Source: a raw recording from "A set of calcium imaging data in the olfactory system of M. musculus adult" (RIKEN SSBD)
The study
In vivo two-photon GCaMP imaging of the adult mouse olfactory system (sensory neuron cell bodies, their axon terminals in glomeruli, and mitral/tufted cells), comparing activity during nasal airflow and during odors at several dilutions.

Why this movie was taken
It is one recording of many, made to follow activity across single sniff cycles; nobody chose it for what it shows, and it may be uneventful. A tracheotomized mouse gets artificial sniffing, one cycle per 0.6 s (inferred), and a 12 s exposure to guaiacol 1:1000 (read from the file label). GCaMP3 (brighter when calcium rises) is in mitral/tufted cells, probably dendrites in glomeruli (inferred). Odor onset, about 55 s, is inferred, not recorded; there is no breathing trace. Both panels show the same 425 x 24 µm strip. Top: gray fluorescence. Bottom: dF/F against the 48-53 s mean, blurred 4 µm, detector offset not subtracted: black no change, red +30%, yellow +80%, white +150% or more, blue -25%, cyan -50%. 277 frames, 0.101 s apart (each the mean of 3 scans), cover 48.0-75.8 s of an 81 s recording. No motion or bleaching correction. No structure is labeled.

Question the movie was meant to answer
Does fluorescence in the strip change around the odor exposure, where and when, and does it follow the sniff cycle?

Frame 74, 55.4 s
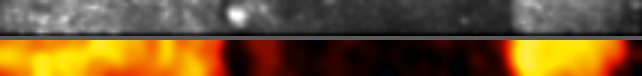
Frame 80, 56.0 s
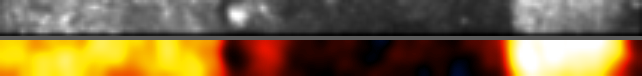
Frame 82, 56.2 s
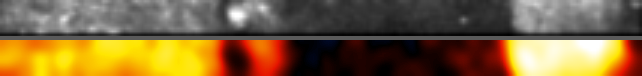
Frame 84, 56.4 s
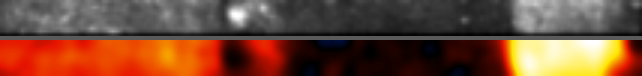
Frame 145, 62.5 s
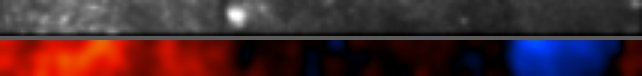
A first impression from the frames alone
The most strongly driven glomerulus falls below baseline during odor, then resumes sniff-locked responses as odor probably washes out. Seen: mitral/tufted signal climbs to about +140% with almost no sniff ripple, crosses its pre-odor mean near 58.5 s, and stays near -14% without its airflow swing until about 69.8 s. It then returns sniff by sniff to about +65%, with deep troughs. The neighboring territory follows nearly every sniff throughout. My notes record the same sequence in three other recordings of this strip. Known: strong odor can limit sensory neuron spiking through sodium channel inactivation, and sensitive mitral/tufted glomeruli can respond less above an optimal concentration. Inference: high-affinity receptor input passes through its working range too fast to see at onset, is blocked at full dose, and passes back through that range during washout, so a silent glomerulus could mark the best ligand match. Lateral inhibition or mitral/tufted block are rivals.

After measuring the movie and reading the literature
Strongly driven glomerulus goes quiet during odor, then rebounds
In four of four recordings of one spot in a mouse's olfactory bulb, the patch most strongly driven by guaiacol lost its sniff-by-sniff response after about three to five seconds of odor and regained it only seconds after the odor probably ended, as in a published effect in which the most sensitive nose neurons are driven too hard to fire.

What cannot be settled comes first. The cause needs sensory axon terminals, lower doses, an odor trace and blockers. None is available, and all four recordings are one strip, probably one glomerulus in one mouse.

A glomerulus reports one type of sensory neuron. Here the right-hand patch, about 70 um wide, is the most strongly driven at odor onset (at least +142%, display-limited). In 4 of 4 recordings it then loses its sniff ripple (0.066-0.116 before odor, 0.009-0.014 during) and regains it 3-4 s after the left territory's responses drop, which I take as odor end, 2.8-6.5 times larger than before odor. In 3 of 4 it clearly falls below rest (-14%, -17%, -6%); in FOV1_10 it is only -3%, with 7 of 12 cycles below the pre-odor range. Sniffing goes on meanwhile: the left territory follows each sniff in 4 of 4, and B keeps its airflow ripple to 63.5 s, then weakens in three of four, to 53% in FOV1_10. Motion, frame repeats and bleaching do not explain the sequence.

The first reader's observation holds, with two corrections: the fall below rest is not general, and the early phase is not ripple-free. A small ripple opposite to the left territory is present in 4 of 4 and exceeds a smooth-decay null. On exit the patch leads by 21-31 degrees, shrinking to 7-14, in 4 of 4; a zero-lag simulation does not give this.

I favor depolarization block of sensory neurons (65%), mainly because PMC11633753 describes the same slow sequence in the most sensitive glomerulus, finds it in sensory terminals with feedback inhibition blocked, and models it. My data are consistent with block but do not show it. Inhibition scaling with the left territory is unlikely, because its mean is equal or higher in silence than in recovery to within 0.01 (4 of 4). Inhibition from outside the strip and adaptation remain open, adaptation especially for FOV1_10. 'Best ligand match' is untested.

The main finding is thus a new case of a known kind. What may remain new is the phase detail and B, which falls to about -20 to -26% and loses its airflow ripple after odor (4 of 4). The order of B's fall and the patch's return depends on threshold, so I make no causal claim. My searches for the phase result did not run, and the probable source, Iwata et al. 2017, could not be read.

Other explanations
(1) Inhibition scaling with the left territory, about 5%. For: R is quiet while L is active; early ripple is antiphase to L. Against: L mean in R's silence vs recovery is 0.39/0.40, 0.40/0.35, 0.41/0.33, 0.38/0.38, while R goes from -0.24, -0.08, -0.27, -0.13 to +0.49, +1.07, +0.62, +0.76 (4 of 4). (2) Inhibition from glomeruli outside the 24 um strip, about 10%: not testable. (3) Transduction adaptation or presynaptic feedback, about 12%; more tenable for FOV1_10, which hardly falls below rest. Against: airflow ripple is also lost (4 of 4); feedback blockers did not stop it in PMC11633753. (4) Block or feedforward inhibition in mitral/tufted cells, about 5%: terminals show the effect in PMC11633753. (5) Receptor-level inhibition by guaiacol, about 2%: does not explain large onset. (6) Artefact as cause of the slow sequence, under 1%.

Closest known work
PMC11633753 (opened), nearest. Same: mitral/tufted glomeruli, most sensitive glomerulus, strong odor, short peak, fall below baseline, delayed rebound; attributed to depolarization block. Different: ethyl tiglate and hexyl acetate, GCaMP6f, urethane; no analysis within the sniff cycle in the passages read. Left as possibly new: phase details on entry and exit, and B's late silence. PMC11908152 (opened): sensitive glomeruli respond less above an optimal dose, attributed to inhibition, stated not to be rapid adaptation. PMC8059884 (opened): suppressed mitral/tufted calcium usually tracks reduced glutamate; no such rebound in the passages read. PMC6397952 (opened): spikes coding concentration decrements. PMC6666444, PMC3098702, PMC9757753: not in the open collection, not tested.

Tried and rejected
Motion: median shift at most 0.33 raw pixel, about 0.65 um. Repeated frames: none. Averaging: three scans per frame give 0.101 s, about six frames per sniff, enough to keep the ripple, as L and the pre-odor patch show. Excerpt: the file ends at 75.8 of 81 s with R still rising, so its final level is unknown. Black level: inflates gray percentages, not timing or sign. Color limit: hides the true peak. Detrending: smooth-decay null and zero-lag simulation do not reproduce the antiphase ripple or phase lead. Indicator saturation could flatten ripple at the peak; it cannot alone give antiphase ripple or the later silence (inference). Withdrawn: 'B's fall precedes R's return in all four'. This holds at R floor +0.05 and +0.10, but at +0.03 the two are within 0.1 s in FOV1_10 and coincide in FOV1_9, so order is unsettled and R driving B is not excluded. Also withdrawn: 'B keeps nearly all its ripple', true to 63.5 s only. The 0.29 'max after 73 s' for main in a check was a color lookup error; corrected to 0.66. Silent R does not sink to the gap level (0.123 vs 0.101).

